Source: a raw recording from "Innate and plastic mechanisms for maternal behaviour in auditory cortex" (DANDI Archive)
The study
Isolated mouse pups emit ultrasonic distress calls, and virgin females can learn to retrieve them while co-housed with a mother and litter. The authors imaged calcium in excitatory or inhibitory auditory cortex neurons of female mice during pure tones, recorded pup calls and calls morphed in tempo, to ask how much call sensitivity is innate and how experience and oxytocin shape it.

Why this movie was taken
It is one of many recordings in a group testing the role of oxytocin neurons. Mouse OXTHALO-10 (C57BL/6 listed), a virgin female, was co-housed with a mother and litter; slowed calls were played while her oxytocin neurons were inhibited with halorhodopsin. Imaging was 24 h after her first retrieval. Here, calls with changed inter-syllable intervals were played; sound times are not stored. The session label contains 'j6a', listed among the prototypes, probably the base call. Two-photon imaging in vivo, one grey panel: synapsin-driven GCaMP6f in neurons, brighter as calcium rises with firing. The clip is a 59.14 s excerpt (232 frames, about 3.9 per s; raw frames 468-701 of 2020), with a 3-frame running mean (0.8 s), slight smoothing, fixed contrast and gamma 0.7. No motion or bleaching correction. Scale and depth are not recorded; orientation may be rotated or mirrored.

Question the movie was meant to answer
Which neurons, if any, change brightness while tempo-morphed pup calls are played, and when and how strongly?

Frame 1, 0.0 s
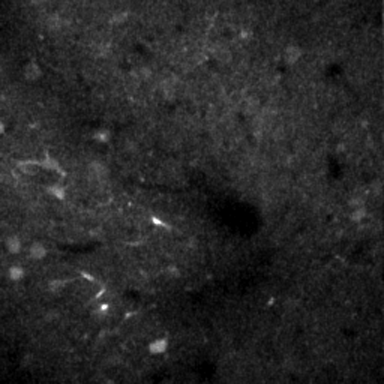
Neurons of the auditory cortex sit here in a dense neuropil of axons and dendrites that carry sound-driven input from the thalamus and other cortical cells. When a neuron fires, calcium enters through voltage-gated channels and GCaMP6f brightens within a fraction of a second, then dims over roughly a second as calcium is cleared. In virgins, excitatory responses to pup calls are known to depend on tempo, and co-housing with a mother can broaden that tuning. Oxytocin is thought to help by quieting local interneurons and so releasing the principal cells when calls arrive [PMC4649022]. Its source neurons lie in the hypothalamus, outside this field. They were silenced during earlier sessions when slowed calls were played, not during this recording, so the recording probes how well this cortex handles altered tempos after learning with that signal reduced.

The sampled network looks sparsely labelled or mostly quiet: a few rounded cell bodies stand out modestly from dim neuropil, while short, intense segments are probably neurites crossing the optical plane. A branched process curves among them. The large dark gap and the thin dark band are probably blood vessels, which contain no indicator. One frame cannot separate active cells from those with high resting calcium or heavy expression; the evenly filled somata could be the latter. No response to sound can be claimed yet.

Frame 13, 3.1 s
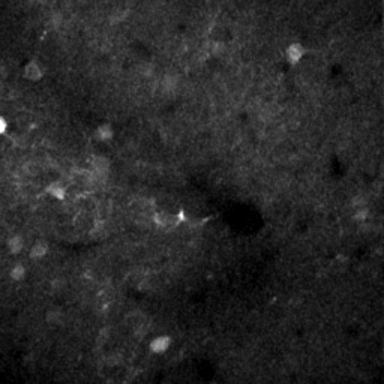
Individual neurons fire at different moments rather than the network rising as one. A neuron near the upper left brightens by 0.5 s, peaks near 1.0 s and then subsides. At about 1.0 s the triangular neuron beside the branched process brightens along with its short dendrites, then eases back. By 2.0 s a previously faint soma at the upper right is bright, its ring shape reflecting GCaMP6f kept out of the nucleus, with a neurite showing at its side. It is dimmer again by 3.1 s. Such a fast rise and slower fall probably reports a short burst of spikes, while the evenly filled somata stay nearly steady.

Two later risers follow. A small body beside the large vessel, flanked by thin processes, climbs about fivefold from 2.0 s to 3.1 s, and a cell at the left edge brightens sharply from 2.6 s. Sideways drift does not explain the edge cell, because the field was displaced just as far at 1.0-2.0 s while that cell stayed dim. The intense neurite segments near the bottom fade over the same seconds. The branched process also fades while fine neurites appear nearby, which could be a change of focal plane as easily as dendritic calcium. Staggered timing could reflect different call syllables or spontaneous firing; without sound times, neither can be assigned.

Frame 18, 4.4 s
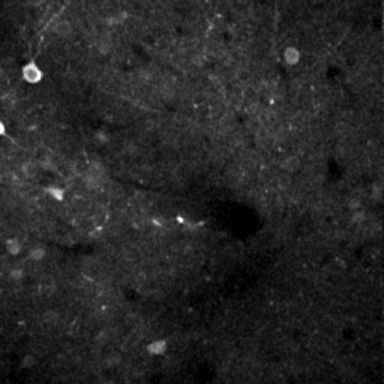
The upper-left neuron, which had brightened briefly earlier, now goes through a larger calcium rise, probably a burst of several spikes. It is dim until 3.6 s, then its cytoplasm climbs steadily to an intense ring around a darker nucleus at 4.4 s. Beaded processes leading from its upper side brighten with it, consistent with spikes travelling back into the dendrites and opening calcium channels there. The upper-right neuron dims over the same interval, as expected if it is clearing calcium after its earlier burst, so the two cells are out of step. The left-edge cell peaks near 3.6 s, and the small body beside the large vessel stays raised throughout.

The tissue also moves in depth around 3.6-3.8 s: the fine strands around the triangular neuron break into spots, a thin dark vessel sharpens, and the small body beside the large vessel changes from upright to round. That shift could explain part of these changes, including the upper-right cell's rounder outline. However, the upper-left cell keeps brightening from 4.1 to 4.4 s while its surroundings hardly change, which favours real activity. Whether a call drove it remains unknown.

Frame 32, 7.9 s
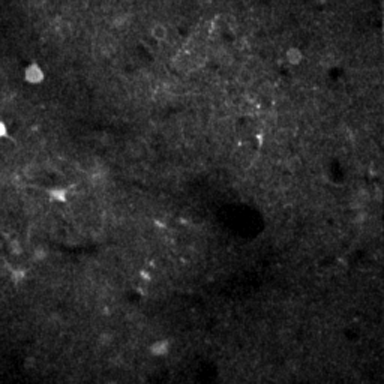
The upper-left neuron is probably past its burst and pumping calcium out. Its cytoplasm stays intense to 4.9 s, then dims through 7.9 s, losing half of its rise in about four seconds. That is slow for GCaMP6f after one burst, so continued weaker firing may prolong it. Its ring evens out into a filled disc by 6.4 s, while the vessels and neighbours still hold their outlines, so calcium and indicator clearing more slowly from the nucleus than from the cytoplasm explain it better than a shifted plane.

Neurites join in before any clear movement. Two compact spots above the large vessel appear together by 6.4 s and peak near 6.9 s, as if they belonged to one axon or dendrite. From about 7.4 s the tissue drifts slightly in depth: the large vessel gains a crisp rim, a faint ring-shaped cell appears, and the triangular neuron and a lower-left cell show more of their processes. These late gains cannot be counted as shared firing. The left-edge cell stays bright after having been dim until 2.3 s, so its calcium is raised; strong expression alone would not switch on.

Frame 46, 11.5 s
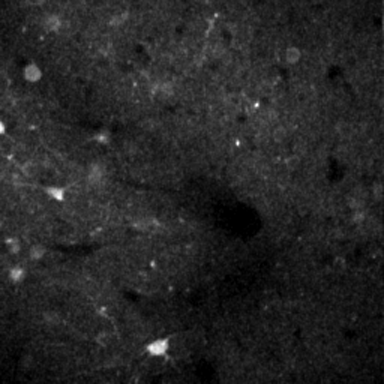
Several neurons probably fire in turn, still without a network-wide rise. At 8.4 s a branched arbor in the upper centre lights up as fine dendrites radiating from a hazy core, with a beaded process above, and most of it fades by 9.7 s. This is consistent with spikes invading the dendrites of a cell lying just off the plane. A soma above the upper-left neuron brightens at about 9.0 s and fades too. A slight change of depth lasts until about 9.5 s, so some of both changes could be displacement.

The lower-left neuron gives clearer evidence: its soma flares by 9.2 s and falls sharply by 9.7-10.0 s, while two round cells beside it stay nearly steady. The height of the flare may include the depth change, but once the plane is back at 10.2 s the soma is still about three times brighter than at 6 s. Calcium therefore did rise.

The triangular neuron peaks at 9.7-10.2 s with dendrites on both sides. The paired spots above the large vessel rise together again at 11.0 s, and a small soma brightens. The bottom neuron is last, more than doubling between 10.7 and 11.5 s as its dendrites become visible. Vessels and steady somata hold their outlines then, which makes a burst the best explanation. The upper-left neuron continues to dim. These staggered events could be spontaneous or call-driven.

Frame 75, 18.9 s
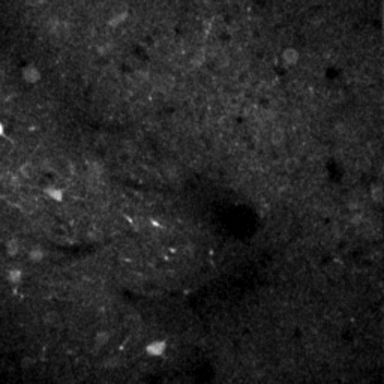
Activity continues in both cell bodies and fine processes on a steady plane. The bottom neuron is probably firing less and clearing calcium: its dendrites are visible at 12.8 s but mostly lost by 15.4 s, and its soma dims over several seconds. That is slow for GCaMP6f after one burst, so tapering spikes may prolong it. The triangular neuron is dimmer too, and the upper-left neuron keeps fading. Two somata rise again instead: the lower-left neuron between 13.8 and 14.6 s, and the left-edge neuron from about 14 s, with its process showing by 15.1 s and its brightness lasting to 17 s.

Neurites light up at separate moments. A short segment between the triangular neuron and the large vessel brightens by 14.1 s together with a dendrite-like process next to the triangular soma, then loses about half of its brightness by 18 s. A long, beaded process in the upper field shows at 15.4 s, weakens by 16.4 s and is gone by 17.7 s. The paired spots above the large vessel rise together, more weakly, at 16.1 s. The nearby somata and vessels change little, which favours calcium entry in axons or dendrites over a focal shift. The scattered spots at 18.9 s are too new to judge. None can be tied to a call.

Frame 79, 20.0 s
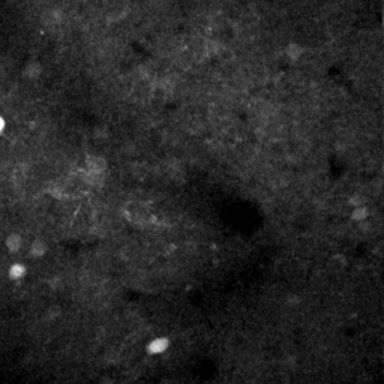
The cortex has probably moved in depth, so most of what changes here is which parts of the neurons are sampled, not their calcium. Little happens until 19.5 s. By 20.0 s the triangular soma is replaced by faint dendrite-like strands, and a dim round cell body appears beside it. The bright neurite spots near the large vessel blur and fade, the upper-right ring becomes a faint angular patch, and a pair of dim somata at the field's edge becomes clearer. GCaMP6f clearance cannot reshape so many cells together; an animal's movement or posture change could displace the brain this way, as running does in awake mice [PMC7318612].

The lower-left neuron brightens strongly from 19.7 s, about doubling by 20.0 s, and turns round, while its two neighbours become only slightly larger and clearer. A burst is possible, but the plane may simply cut nearer its centre. The bottom neuron's oval outline and higher brightness carry the same doubt. No call response can be inferred from this step.

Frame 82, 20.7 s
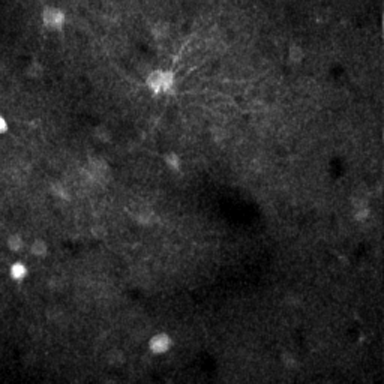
The cortex is still moving in depth, and the plane now cuts through a large neuron in the upper centre that was hidden below or above it. Its soma appears by 20.2 s as a notched ring of GCaMP6f-filled cytoplasm, and by 20.7 s fine dendrites radiate from it on several sides. This is probably the off-plane cell suggested by the arbor at 8.4 s. A burst invading its dendrites could add to the brightness, but a small soma appears near the large vessel at the same moment, the triangular neuron's strands blur away, and the bottom neuron becomes rounder and slightly dimmer, so movement explains much of the change.

A second soma, above the upper-left neuron, also appears by 20.2 s and is bright and angular by 20.7 s. It lies where a soma brightened briefly at 9.0 s, so this is probably the same cell, sampled again as the plane moves. The upper-left neuron itself stays a faint disc. The lower-left neuron keeps brightening to 20.5 s while its two neighbours stay nearly steady, which leaves firing possible there. These gains are not evidence of a shared call response.

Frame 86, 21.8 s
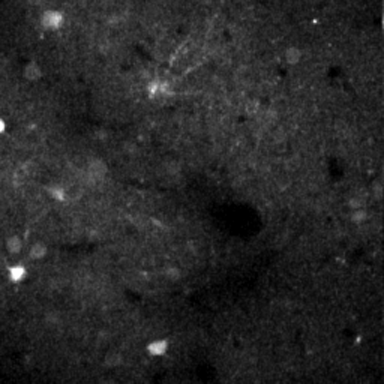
The large upper-centre neuron is probably in, and then past, a burst that filled its dendrites. The brain has drifted back towards its earlier depth, so by 21.0 s its notched soma shrinks to a hazy clump while the dendrites stay clear. The small soma near the large vessel is almost gone, and that vessel regains a crisp rim. Vessels and dark cell outlines now nearly match the view at 18.9 s, yet no arbor showed there then, so depth alone does not account for it. The hazy core with radiating dendrites recalls the arbor at 8.4 s, strengthening the idea that both views are of one cell.

From 21.2 to 21.8 s the landmarks hold while the dendrites fade, the longest branches most. Calcium is probably clearing there, since thin processes have much membrane for their volume and clear quickly, although a small residual shift could contribute.

The lower-left neuron stays about three times as bright as at 18.9 s although the plane has largely returned, so its calcium has really risen; its outline turns angular with short processes. The cell above the upper-left neuron keeps a bright soma and shows its own processes briefly near 21.2 s. No call response can be assigned.

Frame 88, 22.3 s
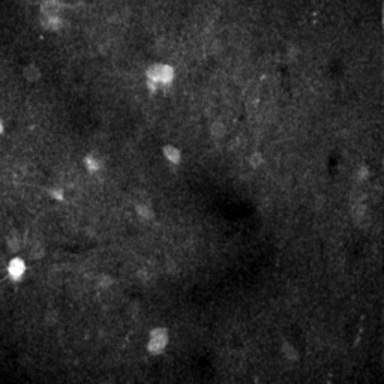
The cortex has moved in depth again, reversing the drift back seen at 21.8 s, so the plane now meets a different set of neurons. The upper-centre cell's hazy clump broadens at 22.0 s and becomes a large, bright, notched soma by 22.3 s as its dendrites vanish. That continuity supports the view that the clump was this neuron's edge. Its brightness may include raised calcium, but a plane through more of its cytoplasm would be enough.

By 22.3 s a compact soma also appears beside the large vessel, probably the one glimpsed at 20.7 s. Another brightens within a dim patch near the triangular neuron, while the cell above the upper-left neuron blurs into a hazy patch. The large vessel's rim blurs, and the two round cells beside the lower-left neuron fade. Simultaneous gains and losses across the field point to displacement, not shared firing.

The lower-left neuron turns round but stays intense. It was dim at 18.9 s, so strong expression alone does not fit, and sustained calcium or continued firing is more likely. No call response can be assigned.

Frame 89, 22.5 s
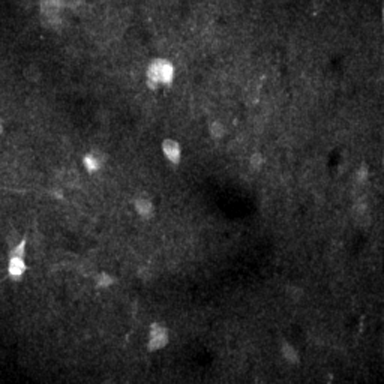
The cortex is still moving along the same depth shift, so the plane is now cutting deeper into some neurons and leaving others. The upper-centre neuron's notched soma becomes fuller and rounder, and the soma beside the large vessel enlarges into a ring brighter on one side, probably cytoplasm around its nucleus. A small angular soma and a rounder dim one emerge nearby, while the upper-left neuron, the left-edge cell and the thin dark vessel fade. Calcium clearance would not erase a vessel, so displacement explains these opposite changes best.

The lower-left neuron gains a bright, tapering extension in about 0.2 s. This could be the base of its main dendrite entering the plane, but it lies where a faint neighbouring cell sat, so it may belong to that cell; frame averaging could also overlay two depths. The soma was already intense, so the extension alone is not evidence of a new burst. No call response can be assigned.

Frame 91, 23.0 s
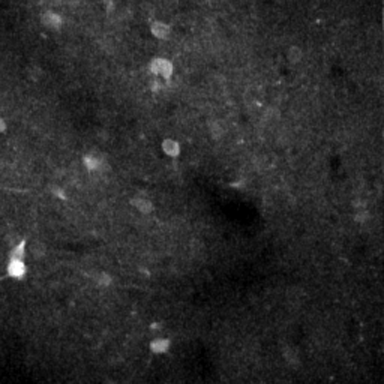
The cortex reaches its largest displacement near 22.8 s and is then moving back, so the plane again samples different parts of the same neurons. Little changes until 22.8 s, apart from a faint ring forming above the upper-centre neuron, which is a clear soma by 23.0 s. A faint ring was seen at the same place at 8.4 s and 21.0 s, so this is probably that cell. The soma beside the large vessel becomes a thinner ring around a darker nucleus with a faint process below it, and the bottom neuron's outline gives way to a small spot and an oval. The left-edge cell and the thin dark vessel partly return. Because each frame averages 0.8 s, the view at 23.0 s probably mixes two depths. Calcium clearance could contribute to the upper-centre neuron's dimming, but its altered notch points to displacement.

The lower-left neuron keeps its tapering extension, with faint cells now visible on either side, so the extension may be its own main dendrite rather than a neighbour. Its soma fills in by 22.8 s and stays intense, consistent with sustained calcium. No call response can be assigned.

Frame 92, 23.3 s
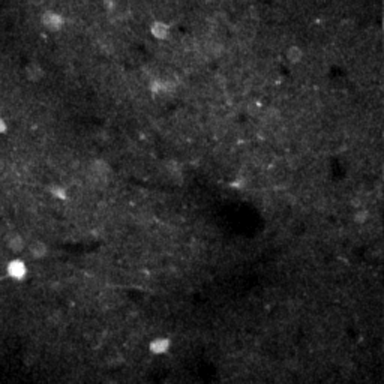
The cortex has moved back toward the depth seen before 22.3 s, so several neurons have left the plane rather than fallen silent. Between 23.0 and 23.3 s the upper-centre neuron loses its whole soma, leaving a hazy clump that probably grazes its edge and dendrites. The ring-shaped soma beside the large vessel and the compact one near the triangular neuron's former place give way to faint patches, while both vessels sharpen. GCaMP6f decay is too slow to erase somata in one frame, and it would not redraw vessels.

The lower-left neuron stays round and intense without its extension, and two faint cells reappear beside it. One lies where the extension was, which weakens my 23.0 s preference for its main dendrite; a neighbour at another depth remains possible. With the landmarks again close to the view at 18.9 s, this soma is about three times as bright as it was then, so its calcium is raised and has stayed so for more than three seconds. The bottom neuron shows no clear calcium change, and no call response can be assigned.

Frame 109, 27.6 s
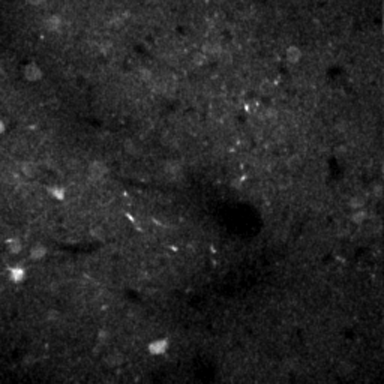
Calcium activity is appearing in fine processes as the cortex settles. Beaded neurite spots line up above the large vessel by 24.8 s and stay clear to 26.1 s, then weaken and regroup. They include the pair seen at 6.9, 11.0 and 16.1 s, which again rise and fall in step; they climb from 23.6 s to 25.1 s while vessels and dark cell outlines hold, which favours calcium entry into one shared process. On the vessel's other side, short segments are faint at 25.6-26.1 s, then become intense by 26.9 s and stay so. The tissue shifts briefly at 25.6-26.1 s, but before and after that the landmarks match, and the segments are bright only after, so calcium entry is likely there too.

Some somata still report the shift: the ring-shaped cell above the upper-centre neuron fades after 24.1 s, and the hazy clump returns at 25.6-26.1 s, then is lost. The lower-left neuron turns from angular to round and back in step with the clump, so its short fluctuations are poor evidence of separate bursts. It nevertheless stays more than twice as bright as at 18.9 s and declines slowly, which fits prolonged firing or slow clearance. The bottom neuron stays bright. No call response can be assigned.

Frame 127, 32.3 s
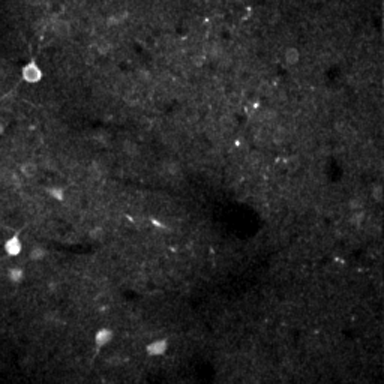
Three neurons probably fire bursts in a plane that is finally fairly steady, making this some of the clearest activity so far. Between 30.0 and 30.7 s, the upper neighbour of the lower-left neuron and a faint cell beside the bottom neuron brighten with a process each. The neighbour climbs further by 31.5 s, when a long dendrite shows, probably as spikes travel back into it. The upper-left neuron follows, rising by 31.5 s to an intense ring with dendrites at 32.3 s, its second large rise. Vessels and nearby cells keep their outlines, which favours calcium entry over displacement.

The lower-left neuron dims over several seconds while keeping its position, as expected if its firing has tapered and calcium is being cleared. The bottom neuron stays steady. Earlier, one neurite segment near the large vessel brightens between 27.6 and 29.2 s while its neighbour holds, and that neighbour then weakens by 30.2 s, suggesting separate calcium signals. The paired spots above the vessel rise together once more by 32.3 s. The two early soma risers could share input, and the upper-left neuron's delay could reflect later input, but spontaneous firing remains possible without sound times.

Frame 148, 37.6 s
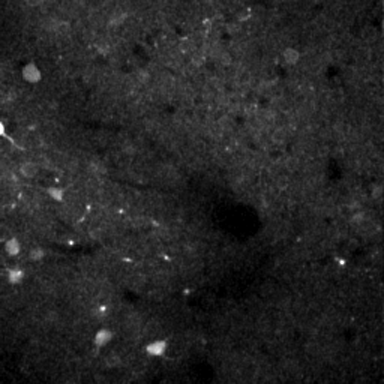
Neurons here fire in sequence on a stable plane, and the earlier bursts decay. The bottom neuron brightens by 33.3 s with several dendrites showing, eases, rises again by 34.8-35.3 s, then dims as the dendrites are lost, as expected if two bursts invaded the dendrites and calcium was then cleared. The left-edge neuron makes a small rise at 33.8 s. The lower-left neuron flares by 35.6 s and falls by 36.9 s, and the cell beside the bottom neuron brightens modestly at about 36.6 s. The left-edge neuron then rises much more, intense with a long process by 36.9 s and peaking at 37.6 s. Vessels and steady somata hold their outlines, which favours calcium entry over displacement.

The upper-left neuron's ring fades to an even disc within about three seconds, repeating what it did between 4.9 and 6.4 s, so slower nuclear clearance is the likely cause both times. The lower-left neuron's upper neighbour also dims gradually.

Neurite segments fade near the large vessel while several spots brighten elsewhere by 37.4 s. One compact spot above the cell beside the bottom neuron flares at 33.8 s and again at 35.8 s, probably a process seen end-on. The staggering argues against a single network-wide response, but not against call-driven firing.

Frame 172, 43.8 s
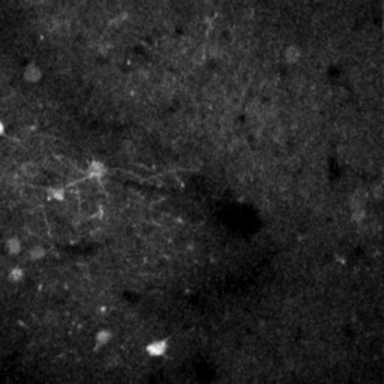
Several neurons probably keep firing in turn, ending with a cell whose dendritic tree becomes visible. The cell beside the bottom neuron brightens again by 38.7 s with a thick process, peaks near 39.2 s and then dims, as expected when a burst's calcium is cleared. A beaded process at the upper edge peaks at 39.7 s, and at 41.0 s fine branches show faintly where the upper-centre neuron's arbor lies, without its core. The left-edge neuron dims to 40 s and rises again by 41.7 s, about when the bottom neuron brightens and stays bright and the end-on spot flares once more.

Near the triangular cell, one dendrite shows at 41.7 s and strengthens at 42.8 s; by 43.8 s a soma and fine dendrites radiating from it are bright. Neighbouring somata largely keep their places, which favours spikes invading the tree. However, the large vessel changes outline slightly and scattered neurites appear, so some depth movement may contribute. The dendrite leading the soma could reflect its faster calcium rise or that drift. It runs toward the triangular cell, but this does not show a synapse. The earlier neurite spots fade, and no event can be tied to a call.

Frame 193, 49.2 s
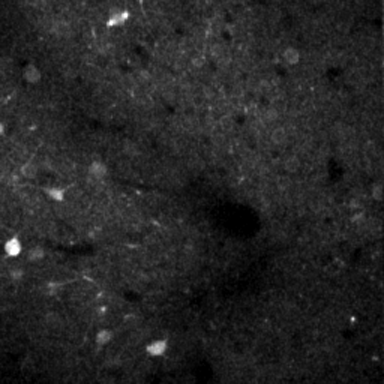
Neurons keep firing bursts one after another, now on a plane steady enough to follow their decay. The cell beside the triangular neuron peaks at 44.5 s with its dendrites. Most are gone by 45.6 s, while its soma dims over several seconds in the same place, as expected if thin processes clear calcium faster. This makes a burst, rather than depth drift, the main cause of its appearance at 43.8 s.

The upper neighbour of the lower-left neuron is faint until 45.6 s, climbs at 46.6 s and is intense by 47.4 s with a long dendrite. The dendrite then fades while the soma stays bright, so this second large rise is probably a strong burst or continued firing. The lower-left neuron itself dims.

A soma at the upper edge flares by 48.1 s with fine processes that largely fade by 49.2 s. Its bright ends may be cytoplasm flanking a nucleus. A curved neurite near the bottom cells brightens last, perhaps with separate calcium entry. No call can be assigned.

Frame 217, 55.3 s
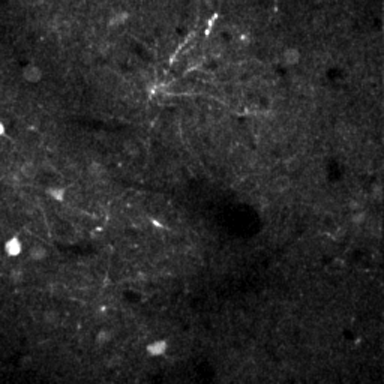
The large upper-centre neuron probably fires a burst that invades its dendrites, on the clearest view of this cell so far. Nothing marks it at 54.3 s; beaded branches show faintly by 54.8 s, and by 55.3 s a bright core and fine branches spread widely through the neuropil. The large vessel and steady round somata keep their outlines, so calcium entry explains this better than displacement, and also makes the 8.4 s arbor more likely real firing. One dark band looks sharper, so slight drift may add some branches.

Other cells fire first. The upper-edge soma dims until 50.7 s, flares a second time at 51.2 s as strongly as before, and then fades over several seconds. The left-edge neuron brightens from 52.2 s, with its process clearest at 53.3 s and its peak near 54.3 s. The upper neighbour of the lower-left neuron dims until 53.3 s, then flares again by 54.3 s. A beaded neurite at the upper edge stays bright from 52.2 s, and the end-on spot flares at 52.7 s. At 53.3 s a thin process reaching the triangular neuron and the segment beside the large vessel brighten together, as they did at 14.1 s, but the triangular soma does not follow, so ownership is uncertain. No call can be assigned.

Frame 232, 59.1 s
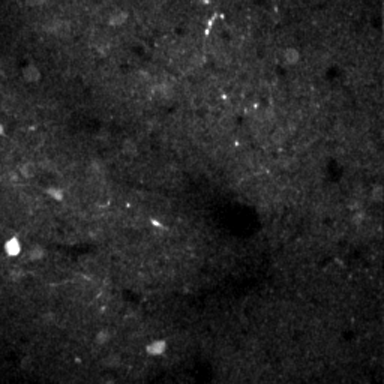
The large upper-centre neuron has probably stopped its burst and is clearing calcium, thin processes first. Its longest branches fade by 55.8 s and the thicker ones by 57.3 s, leaving a hazy patch that may be out-of-focus soma calcium. Vessels and round somata barely change, so this decay supports a burst. The beaded neurite at the upper edge stays bright while the nearby beaded branch fades, so it probably belongs to another cell.

Compact spots appear beyond that arbor. The recurring pair above the large vessel starts by 56.6 s, peaks together at 57.6 s and has lost about a third of its brightness by 59.1 s. Its two members have risen and fallen in step throughout, so they probably lie on one axon or dendrite, as boutons or as places where it crosses the plane. A further spot peaks later, near 58.4 s, and so carries a separate signal.

The upper neighbour of the lower-left neuron shows its long dendrite at 57.3 s, perhaps another short burst, although its soma is too bright here for its size to be judged. The left-edge and triangular neurons dim. The cell bodies remain asynchronous to the end, and without sound times no response to altered tempo can be shown.

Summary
Auditory cortex neurons turn spikes into calcium rises: channels open in the soma and dendrites, GCaMP6f brightens, and the signal falls over seconds as firing stops and calcium is cleared. Here a few neurons fired in turn while most stayed quiet. The upper-right neuron peaked at 2.3 s, and the left-edge neuron rose repeatedly, at about 3.6, 15, 37.6, 41.7 and 54 s. The upper-left neuron peaked near 5 s and again at 32.5 s, each time as a bright cytoplasmic ring that evened out within about three seconds. The bottom neuron rose at 11.5, 33.3 and 42 s. The lower-left neuron flared at 9.2 s and then stayed bright from about 20 to 30 s. The cell beside the triangular neuron peaked at 44.5 s, and the upper-edge soma at 48.4 and 51.2 s. The upper-centre neuron filled its dendrites at 55.3 s, and probably also at 8.4 and 21.0 s. Where bursts could be followed, dendrites usually dimmed before somata. Neurites and compact spots also brightened, some of them in step. Between about 19.5 and 23.3 s the brain moved strongly twice, so most somata that appeared at 22.5 s reflect a different plane. No network-wide rise was seen.

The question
The movie answers partly. It shows which neurons were active and when, but not whether pup calls drove them. The best evidence for firing comes from rises on a stable plane, most with dendrites showing: the upper-left neuron at 5 and 32.5 s, the bottom neuron at 11.5 and 33.3 s, the upper neighbour of the lower-left neuron at 32, 48 and 54 s, the cell beside the bottom neuron at 31 and 39 s, the cell beside the triangular neuron at 44.5 s and the upper-centre neuron at 55.3 s. Strength can be ranked only roughly, and the upper neighbour's peaks exceed the display range. New somata at 20.0-23.3 s should be excluded, but the lower-left neuron was still about three times as bright once the plane returned. Without sound times and repeated trials, neither tempo sensitivity nor any effect of silencing oxytocin neurons can be judged.

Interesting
1. Two compact spots above the large vessel rose together at about 6.9, 11.0, 16.1, 25, 32.5 and 57.6 s, and almost never apart (correlation 0.97 outside the large movements). They are probably boutons or crossings of one axon or dendrite with recurring input, and the repeats could follow a stimulus. I am sure they are linked, unsure what they are. Align them to the sound log, and image faster at higher zoom with labelled thalamic or cortical axons.

2. The lower-left neuron stayed bright from about 20 s and faded, while its upper neighbour burst repeatedly from 30.5 s. Competition through local inhibition is possible, but the lower-left neuron was already fading before the neighbour's first burst and flared at 35.6 s while the neighbour was still bright, so independent firing is simpler. My confidence is high for the change, low for interaction. Correlate the cells over the full registered recording, then stimulate one while imaging the other.

3. The brain moved abruptly and returned near its earlier plane. Running shifts the cortex in depth by several micrometres in awake mice [PMC7318612], so a posture change or movement, perhaps startled by sound, could cause this. A pure-tone recording from this mouse also has such an episode, while another tempo recording from it does not, so altered calls are not needed. I am sure of the displacement; the cause is a guess. Record body video, running and sound together.

